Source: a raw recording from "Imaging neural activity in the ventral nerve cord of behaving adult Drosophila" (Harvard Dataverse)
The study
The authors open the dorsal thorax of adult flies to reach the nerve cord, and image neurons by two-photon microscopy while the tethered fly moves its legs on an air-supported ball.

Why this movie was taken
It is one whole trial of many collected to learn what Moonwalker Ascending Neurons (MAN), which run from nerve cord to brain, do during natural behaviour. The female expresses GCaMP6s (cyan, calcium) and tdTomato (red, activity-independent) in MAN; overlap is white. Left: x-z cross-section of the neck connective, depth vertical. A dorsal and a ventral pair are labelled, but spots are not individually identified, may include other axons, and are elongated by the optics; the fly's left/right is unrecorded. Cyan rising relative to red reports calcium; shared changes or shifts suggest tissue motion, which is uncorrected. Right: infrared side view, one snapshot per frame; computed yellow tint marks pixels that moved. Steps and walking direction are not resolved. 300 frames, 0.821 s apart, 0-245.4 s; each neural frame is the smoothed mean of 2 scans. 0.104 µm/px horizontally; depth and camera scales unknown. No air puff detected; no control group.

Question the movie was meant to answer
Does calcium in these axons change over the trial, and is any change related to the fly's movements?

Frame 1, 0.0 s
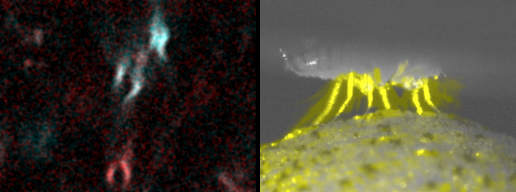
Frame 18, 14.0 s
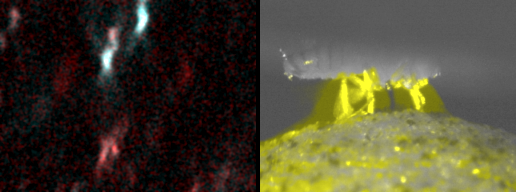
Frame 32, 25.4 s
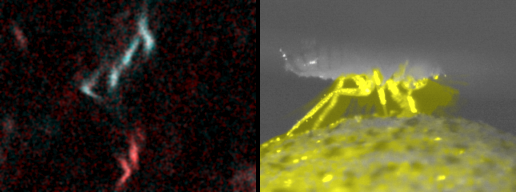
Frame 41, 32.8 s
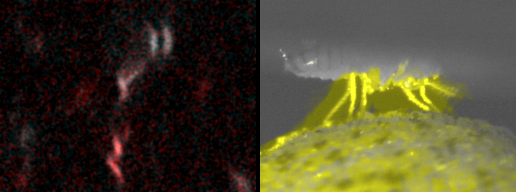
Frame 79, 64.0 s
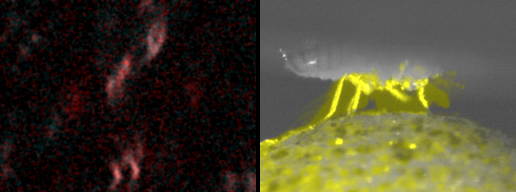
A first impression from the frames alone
One isolated calcium event in the deep profile, strong while the upper axons dip. Seen: GCaMP6s in the deep profile jumps to nearly match tdTomato by 37.8 s, is still high at 41.9 s and fades by about 48 s. At 41.9 s the deep profile is pale with both labels while both upper profiles lean to tdTomato. No comparable event recurs in 245 s. Inference: this profile probably contains working GCaMP6s and is recruited by a rarer input, possibly one opposed to that of the upper axons. At 41.9 s the connective is also displaced and smeared, so a different axon entering the plane is a real alternative.

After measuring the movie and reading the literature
A ventral neck axon fires on its own
In one moving fly, a deep nerve fibre in the neck, probably one of the two ventral "moonwalker" fibres, gave one strong burst of calcium signal that its upper neighbours did not share, and in both of the two other flies where it could be tested the two deep fibres often lit up one side at a time while the upper two rose and fell together.

What could not be tested comes first: the axons were not traced, each fly gave one trial, and the video cannot resolve turning or single steps. Identity, cause and meaning are therefore inferred or open.

Moonwalker ascending neurons carry signals from the nerve cord to the brain. The line labels a dorsal and a ventral pair. The source paper analysed only the dorsal pair, whose two sides were almost synchronous (r = 0.96).

In this movie the two upper profiles behave like that pair (rho 0.87). At 37.8 s the ratio of calcium signal to tdTomato in the deep profile jumps within one frame from 0.39 to 0.98, then decays over about 8 s. The next biggest one-frame rise is about a third as large. tdTomato stays in its usual range, and green fills the red shape (pixel correlation 0.96-0.98). So the event is real calcium in that profile, not another axon entering.

Two of the first reader's claims fail. Smaller events occur at 19, 65 and 137 s. And the axon is not opposed to its neighbours: the event begins while they are bright, 11 of 12 upper dips have no large deep event, and the correlation is positive (+0.35). No distinct movement marks the onset.

Flies 4 and 5 have a separable ventral pair. In 2 of 2 these axons have clear transients, often on one side only. Left-right correlation is 0.23-0.28 for ventral and 0.91-0.93 for dorsal pairs, and one-sided frames number about 60 of 300 against 1-2. Two halves of the same ventral spot agree at 0.92-0.96, so noise does not explain this; nor does removing strongly moved frames change it. Fly1 cannot be tested.

Several measurements limit the claim. The sides are not fully independent (p about 0.05). Fly5's right ventral axon follows the dorsal pair at 0.65-0.68. Fly4's left ventral axon is no redder than the dorsal pair. In the main movie all ratios correlate weakly with image shift.

Each image averages two scans, giving ghost copies and hiding onset faster than 0.8 s. This affects all profiles alike and cannot create a one-profile rise with a 10 s decay. The plane is a single section, so axons cannot be followed. The movies are whole trials, but each is one of many.

Best reading: the deep profile is probably a ventral moonwalker axon, and the ventral sides carry partly separate signals. The nearest paper is the source, PMC6197219, whose A1 descending neurons show a milder left-right separation tied to turning. Ventral activity was not found in the passages read there or in the other papers opened. Aligning ventral left-minus-right signals to the archived treadmill rotations would test its meaning.

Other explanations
1) Another GCaMP-rich axon moved into the plane (first reader's alternative): about 3%. Green fills the same red shape, red is unchanged, and the high ratio lasts about 12 frames through displacements in both directions. The smear at 41.9 s comes 4 s after onset.
2) Focus, motion or display artefact: about 2%. Upper and middle do not make the same jump; brief spikes in a side ROI last one or two frames, not 10 s. Against me: ratios do correlate weakly with shift in this movie.
3) Input opposed to the upper axons (first reader's inference): about 5%. Deep vs upper rho is +0.35 (p 0.004, the smallest possible with 261 circular shifts), +0.36 without the event; at 11 of 12 upper dips the deep ratio is 0.13-0.40. Overlap with one dip is likely coincidence.
4) The profile is a non-MAN axon: about 20%. Not excluded; no tracing.
5) Driven by a visible behaviour: cannot tell. Ball, legs, forelegs and hindlegs at onset are ordinary (tinted-area percentiles 70-77; tint strength on the ball 27th), and snapshots show no unique act; the measurement is coarse.

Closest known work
PMC6197219 (opened, passages read) is nearest. Same flies and line; dMAN events, L-R r = 0.96 (my dorsal pairs reproduce this at 0.91-0.93), linked to pushing down with all legs. Differs: ventral pair not analysed. It also reports A1 descending neurons with L-R r = 0.53, each side tied to turning: the nearest analogue of one-sided activity, in another, descending, cell type. Left as new: that the probable ventral MANs are active, and that their two sides are weakly coupled.
PMC10076225 (opened, searched): connective imaging of many ascending neurons including the MAN split-GAL4 line; no ventral MAN result in the passages found (tables not seen, so it may hold one).
PMC7710706 (opened, searched): MDN-responsive ascending neurons; no MAN recordings found.
PMC12222017 (opened, searched): connectomics; no mention of MANs found.
PMC11446846 (abstract opening only): halting circuits; not compared.

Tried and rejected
Opposition of deep and upper axons: rejected. Separate structure entering the plane: rejected. Behavioural trigger in ball, legs, forelegs, hindlegs, abdomen: none found at the event. Ventral traces in flies 4 and 5 correlate with ball motion (rho 0.33-0.40; p 0.066 for fly5 left, at the resolution limit of the shift test, about 0.004, for the other three), so general movement matters, but not which movement. My earlier '<0.001' p-values were too small: only 261 distinct shifts exist. Lagged left-right ventral relation: maximum r 0.08 and 0.18, at lag 0. Noise ceiling, motion exclusion and threshold tests: passed. Fly5 right ventral ratio correlates with sideways shift (rho 0.26, p 0.004), though left-minus-right does not. Corner blob as the second ventral axon of fly3: no event there, identity unknown.

